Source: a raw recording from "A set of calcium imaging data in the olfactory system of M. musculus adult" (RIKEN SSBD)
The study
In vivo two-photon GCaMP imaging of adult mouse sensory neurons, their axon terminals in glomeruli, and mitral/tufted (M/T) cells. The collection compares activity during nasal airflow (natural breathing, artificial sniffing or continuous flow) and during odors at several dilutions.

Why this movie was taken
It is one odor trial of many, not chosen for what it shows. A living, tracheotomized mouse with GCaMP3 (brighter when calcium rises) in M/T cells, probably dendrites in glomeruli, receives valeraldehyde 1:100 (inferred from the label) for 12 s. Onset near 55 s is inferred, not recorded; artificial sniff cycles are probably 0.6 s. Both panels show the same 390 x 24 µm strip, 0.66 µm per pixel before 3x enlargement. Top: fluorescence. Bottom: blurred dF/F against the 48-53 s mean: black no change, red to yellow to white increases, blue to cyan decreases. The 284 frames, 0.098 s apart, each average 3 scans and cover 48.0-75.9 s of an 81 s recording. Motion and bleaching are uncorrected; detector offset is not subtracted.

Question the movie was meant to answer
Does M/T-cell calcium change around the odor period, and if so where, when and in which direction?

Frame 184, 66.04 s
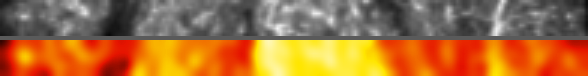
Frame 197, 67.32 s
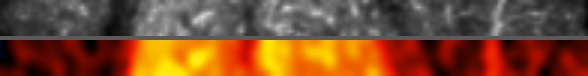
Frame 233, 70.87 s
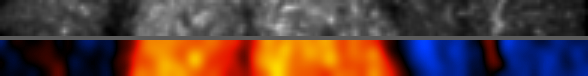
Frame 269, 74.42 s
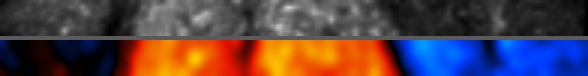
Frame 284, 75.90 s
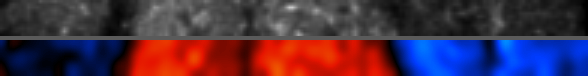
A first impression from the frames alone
Two adjacent glomeruli stay excited for about 9 s after the presumed odor stop while those on either side let go. At 67.91 s the outer and bright-process tufts are at or below baseline, while the two middle territories remain strongly raised with sharp limits, and they are still raised at 75.90 s. Fast clearing in the outer tufts shows that GCaMP3 decay alone is too slow an explanation. Notes and summary report the same division in three other trials. Lingering odor acting on high-affinity receptors is the simplest cause. Prolonged axonal release or persistent depolarization of coupled tufts are alternatives. The first and strongest early responder is not among the persistent ones, so early sensitivity does not predict persistence.

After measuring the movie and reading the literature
Two glomeruli stay active after the odor stops
In 4 of 4 trials from one mouse, three imaged stretches of the olfactory bulb lost their response within about a second of a 12-second smell ending, while two neighbouring glomeruli stayed active for at least the 8 s still in view, one of them pulsing nearly opposite in sniff timing to a neighbour it had pulsed roughly together with during the smell.

What cannot be tested comes first. No odor trace, blank, dilution, axon recording or airflow record comes with these movies, all four trials are one field in one mouse, and the view ends 8 s after the odor. The cause of the after-response is therefore open.

The observation itself is right. Output-cell tufts in a strip of bulb respond to 12 s of valeraldehyde. When it stops, three territories lose most of their signal within a second, while two adjacent ones, G2 and G3, stay raised with sharp borders. This holds in 4 of 4 trials: 51 of 51 post-odor sniff cycles exceed baseline by 3 SD in each of the two, against 0-2 of 51 in the others. In trial 4, where the response began about 0.7 s late, the split came about 0.7 s late too. Motion is at most 0.5 um, saturation trivial, and scan averaging does not alter the timing.

The two territories differ. G2 is nearly tonic; it rises clearly at offset only in trial 1. G3 dips and recovers in 3 of 4 trials, so slow indicator decay is not the reason. G3 also pulses with each sniff. Relative to its neighbour G4 it leads by 34-60 degrees during odor, but is near antiphase afterwards: 5 of 61 cycles lie on the far side during odor, 51 of 51 after; a control pair gives 0 of 61 and 1 of 51.

This is not a wholly new state. In 3 of 4 trials G3 had the same antiphase before odor (30 of 30 cycles), at about half the size. Only trial 1 began in phase (0 of 10), with a small rhythm that may be spill. Carry-over between trials is a lead, no more.

Odor inhaled as before predicts the odor phase, which is not seen. Yet weaker odor acting later, or odor leaving the mucosa between sniffs, could shift it, and sensitive glomeruli often respond more as concentration falls (PMC11908152). Lasting drive with G3's own sniff rhythm enlarged, perhaps by inhibition from neighbours (PMC3432043), and lingering odor are about equally likely, roughly 40% each. Against the first: neighbours' rhythms are weak after odor, and G3's timing already creeps during odor.

Persistence after odor is known in kind: a 2013 title names an 'odor afterimage', but that paper could not be opened, nor could the likely source paper. What may be new is only the sniff timing of the after-response in one glomerulus. Paired axon and tuft imaging with a photoionization detector and blanks would decide.

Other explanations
1. Lingering odor sampled by inhalation, the first reader's favourite: about 40%. For: simplest; slow clearance from line or mucosa fits the slow fall and the raised G2/G3 baselines in T3-T5 (G2 43.6 to 49, G3 37 to 46-50); sensitive M/T glomeruli are often non-monotonic with concentration (PMC11908152), which would give the dip and recovery. Against: simple continued drive predicts G3's odor phase, found in 0/51 post cycles. Absolute G3 phase moves 116-158 deg earlier at the fitted 1.667 Hz (90-185 deg over 1.660-1.674 Hz), i.e. equivalently about 200-245 deg later; G4 moves 9-13 deg (up to 38 deg over that range). A concentration-dependent delay or desorption between sniffs could still do this: not tested.
2. Prolonged OSN release or slow receptor deactivation without odor: about 12%. Needs axon imaging.
3. Coupled depolarization of G2 and G3: about 4%. Adjacency is the only support; their time courses and rhythms differ.
4. GCaMP3 or calcium decay: about 2%. Others lose most signal within about 1 s; G3 dips and recovers in 3 of 4 trials. T1, with no dip, is weaker on this point but still pulses each sniff.
5. Motion, focus, spill, bleaching, data processing: about 2%. Three-scan averaging gives 0.098 s frames, about 6 per 0.6 s sniff; a further two-frame average leaves the post phase unchanged (-149/-166/-163/-173). Cropping to 48-75.9 s hides recovery, not the split. The 24 um strip cuts glomeruli, so 'two glomeruli' is inferred from borders. A plane change between T1 and T3-T5 (profile r 0.76-0.83) could explain their baseline difference.

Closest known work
NEAREST OPENED: PMC3432043 (passages read). Rat M/T intracellular recording; proposes that strongly driven units rhythmically inhibit neighbours, giving opposite respiratory patterns. Same: opposite phases in neighbouring units. Left as new here: the opposite phase seen in an M/T tuft together with persistence after odor, in 4 of 4 trials of one field.
PMC11908152 (opened): non-monotonic M/T glomeruli. Same: could give recovery as odor falls. Differs: concentration series; no offset result in passages read.
PMC6397952 (opened): M/T cells excited by concentration decrements. Differs: awake, single-sniff spikes.
PMC3578271 (opened): OFF responses in juxtaglomerular cells. Differs: interneurons, transient.
PMC3610170 (opened): M/T GCaMP2 with valeraldehyde 1:100; offset responses from changed sniffing. Differs: here sniffing is artificial (inferred).
PMC8578712 (opened): cites mGluR-mediated prolonged M/T odor responses in its discussion. Lead only.
PMC7378796 (opened): sniff-locking, no offset result seen.
PMC5719977, PMC8127944, PMC9352350, PMC4672005 (opened): no post-odor glomerular split in passages read.
NOT OPENABLE: PMC3761593 (Patterson 2013, title says odor representations 'persist as an odor afterimage'), the nearest by title.

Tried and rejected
Slow indicator, drift, saturation, duplicates, scan averaging, spill from G4 as source of G3's post-odor rhythm: tested and rejected.
Claims dropped or narrowed after checking: 'phase switch to a new state' (in 3 of 4 trials it is a return to the pre-odor phase); 'lasting carry-over from trial 1' (one trial, trial 2 and intervals missing, possible plane change); G2 offset step as a rule (1 of 4 beyond its null); G2 phase change (none); G2 and G3 acting as one (time courses differ); G3 dip as universal (3 of 4).
Not trusted: exponential fits of the tail, since G3 first recovers and only 8 s are seen; absolute phase to better than about 30 deg, since it depends on the fitted frequency. G4/G5 undershoot is strong only in T1. PMC8578712's prolonged responses were not followed up.

